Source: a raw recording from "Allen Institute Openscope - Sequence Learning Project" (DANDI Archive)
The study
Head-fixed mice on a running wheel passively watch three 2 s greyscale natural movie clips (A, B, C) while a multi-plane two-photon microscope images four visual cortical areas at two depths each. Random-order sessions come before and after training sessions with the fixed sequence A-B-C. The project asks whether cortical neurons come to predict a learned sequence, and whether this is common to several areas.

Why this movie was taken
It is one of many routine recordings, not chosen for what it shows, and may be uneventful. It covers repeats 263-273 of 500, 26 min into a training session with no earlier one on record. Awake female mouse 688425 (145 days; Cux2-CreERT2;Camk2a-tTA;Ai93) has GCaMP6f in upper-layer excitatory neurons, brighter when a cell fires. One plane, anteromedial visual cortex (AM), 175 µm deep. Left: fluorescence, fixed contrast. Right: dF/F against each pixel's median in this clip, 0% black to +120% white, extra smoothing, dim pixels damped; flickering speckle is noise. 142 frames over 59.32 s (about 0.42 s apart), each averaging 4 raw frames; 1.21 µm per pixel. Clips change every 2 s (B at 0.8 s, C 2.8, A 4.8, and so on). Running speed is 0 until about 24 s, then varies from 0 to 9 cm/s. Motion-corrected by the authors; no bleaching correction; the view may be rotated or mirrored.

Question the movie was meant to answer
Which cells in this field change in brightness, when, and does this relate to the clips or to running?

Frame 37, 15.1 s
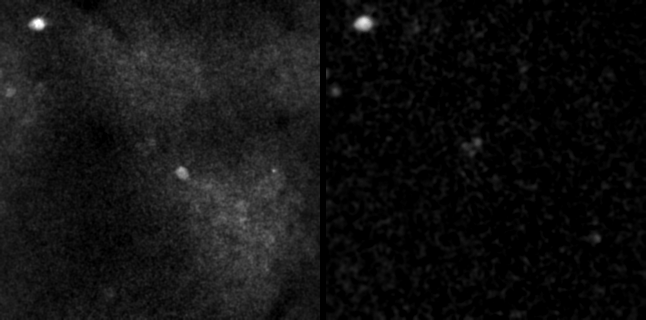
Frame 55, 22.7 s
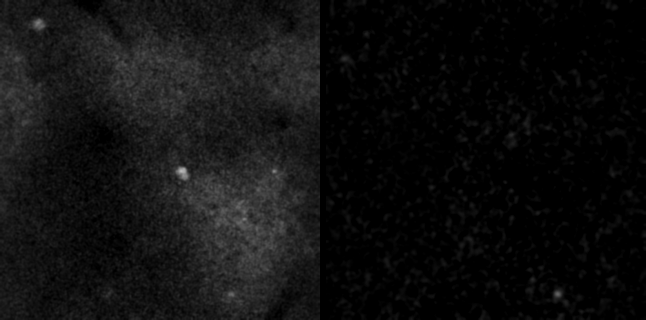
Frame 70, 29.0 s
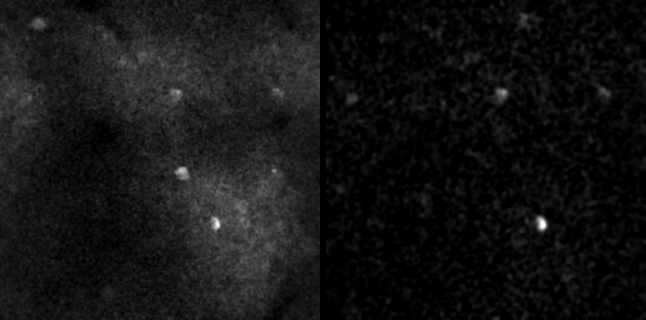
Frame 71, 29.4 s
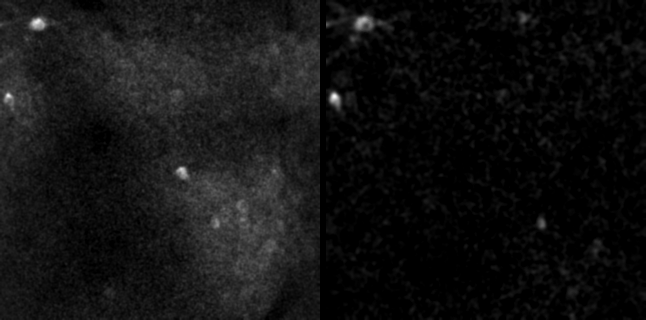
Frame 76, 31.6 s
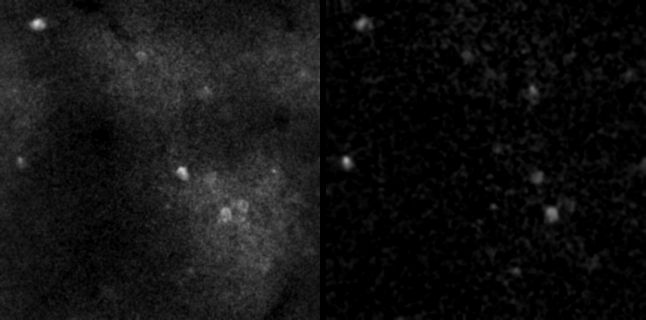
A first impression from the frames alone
Clip C may recruit partly different neurons at rest and during running. The small soma is raised early in C at 15.1, 21.5-21.9 and 51.3 s. A lower-field soma at one fixed place is raised with it in those same C passes, and also at 10.1-10.9 s and until about 16.8 and 52.2 s. The first three passes are before running begins, and the last follows the 48-51 s stop. Neither cell stands out in the sampled frames of C at 28, 34 and 40 s, when another scattered group is raised. A lower-field flash at 46.3 s may be an exception, and two members of the running group return at 58.9 s. If real, state would change which cells carry clip C and not only how many are active, so the mean count (1.1 to 2.6) would hide cells that prefer rest. This is inference from few passes; elapsed time and a focus change after running could also do it.

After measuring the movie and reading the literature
No sign clip C swaps cells during running
Two nerve cells that seemed to answer a film clip only while the mouse sat still are no more than chance would pick out of 34 cells, also fired in a pass at running speed, and barely fired in a later session at complete rest, so this minute gives no good evidence that running swaps the cells that carry the clip.

The first reader saw two small neurons answer clip C while the mouse sat still and drop out when it ran, and asked whether the two states use different cells.

The decisive test, all 500 repeats sorted by fine-scale speed and pupil, cannot be run here; ten passes with 3 s speed bins cannot separate running from elapsed time. What can be tested goes against the reading.

The cells are real. P, near the central neuron, fires 0.4-0.7 s into C at about 15, 21 and 51 s (36, 62, 38%). Q, in the lower field, peaks at about 10, 16, 46 and 52 s (61-82%), mostly later in C. Both are <=10% in the passes at 27, 33, 39 and 57 s, when other cells fire. Focus and registration are steady.

State does not explain them well. P misses two of four rest passes. The 50.9 s pass, counted as rest, lies in a bin averaging 7 cm/s; both cells are strong in it, together with a cell of the "running" group, while passes near 2 cm/s lack both. The association is weak (p 0.52 and 0.21). P and Q are 2 of 34 cells that fall with speed, against 2.5 by shuffling; 3 of 22 are silent in all three passes at 27-39 s, against 4.1. Gaps of three or more passes occur without any state change in 11 of 37 cases in all-rest movies.

On later days the same plane could be matched. At complete rest P is silent in 10/10 C passes and Q weak in about two. During running Q fires at C onset in 4/11, mostly after grey and earlier than before, and P fires to 82% in grey and clip B.

Against my reading: P is 0/11 in C during that running session, as rest preference predicts; the gaps of P and Q coincide; C responses cluster in time more than the shuffles allow (long gaps in 4/21 cells against 47% expected); and ten cells fired in C only before 24 s.

More cells are active in C after movement begins (3-9 of 50 before, 8-16 after, dendrite zones excluded). This is seen; its cause is untested.

Frame averaging cannot make such events, but excerpting ten of 500 repeats can make the apparent sorting. No source paper was found. The nearest opened paper, PMC8967903, already reports positive and negative running tuning in AM; nothing new is established. Ordinary variability is about 75% likely, elapsed time or arousal 13%, true rest preference 10%.

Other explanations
1. True rest preference for clip C. FOR: both absent 26.9-38.9 s; P 0/11 in C in the running session. AGAINST: both strong at 50.9 s (about 7 cm/s), absent near 2 cm/s; not restored in the all-rest session; Q fires at C onset in 4/11 running passes. That last point is weak: latency is only 0.2-0.6 s, against 1.2-1.7 s before, and 3 of 4 follow grey, so it may be a grey-to-clip transition. About 10%.
2. Elapsed time or slow arousal. Rotating the speed series by 4-5 passes turns 12-14 cells negative and none positive, so slow shared structure exists and time cannot be told from speed. For P and Q it must reverse by 45-52 s. About 13%.
3. Focus or lateral shift: flat image correlation, baseline and registration. About 1%.
4. Neighbour or dendrite contamination: possible for P at 45.4 s and from the soma just below Q; main events are compact and in place. About 1%.
5. Processing: the frames average 4 raw frames of one already motion-corrected plane, with no projection; this blurs timing by 0.4 s but cannot create soma-sized events. Excerpting 10 of 500 repeats can readily create the apparent sorting by state, and is part of the preferred explanation.

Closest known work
Nearest: PMC8967903 (Christensen & Pillow 2022; opened). Same: two-photon imaging of mouse visual areas including AM, natural movies, running; reports cells tuned positively and negatively to running in every area, net negative in AM during stimuli. Differs: large sample, no fixed clip sequence; this field is mostly positive.
PMC9481246 (Sadeh & Clopath 2022; passages opened). Same: behavioural change between repeats of one movie alters the population pattern and can pass for drift. Differs: Neuropixels, 30 s movie.
PMC13082715 (Mayer & Mlynarski 2026; passages opened). Same: running can alter the response to some stimuli and not others. Differs: tuning-subunit analysis of Allen data.
PMC8397750 (Xia 2021; passages opened). Same: sparse movie episodes varying from trial to trial. Differs: V1; running not the main variable.
Left as new: nothing established.

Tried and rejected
- Focus/motion step at running onset: none.
- Matching cells to two other sessions by affine fit (residual <1 px): the main-movie run-minus-rest index does not significantly predict (running minus rest session) over 16 C-selective cells, rho 0.36, p=0.17. This also fails to support a stable running effect.
- P's grey responses on day 149 as an omission response: fired at grey after B (2.8, 36.9 s) but also after A (12.8 s) and in B; too few cases.
- Pass overlap: 26.9/32.9/38.9 s share 9-11 C cells; 44.9 s shares 1-2 of them; 50.9 s shares 5-10: mixed, not exclusive.
- Dendrite contamination of the active counts: counts near the two bright neurons are inflated (44.9 s falls from 24 of 68 cells, a check, to 8 of 50), so the dendrite-excluded counts are used.
- First peak detection failed through saturation, replaced in a check.

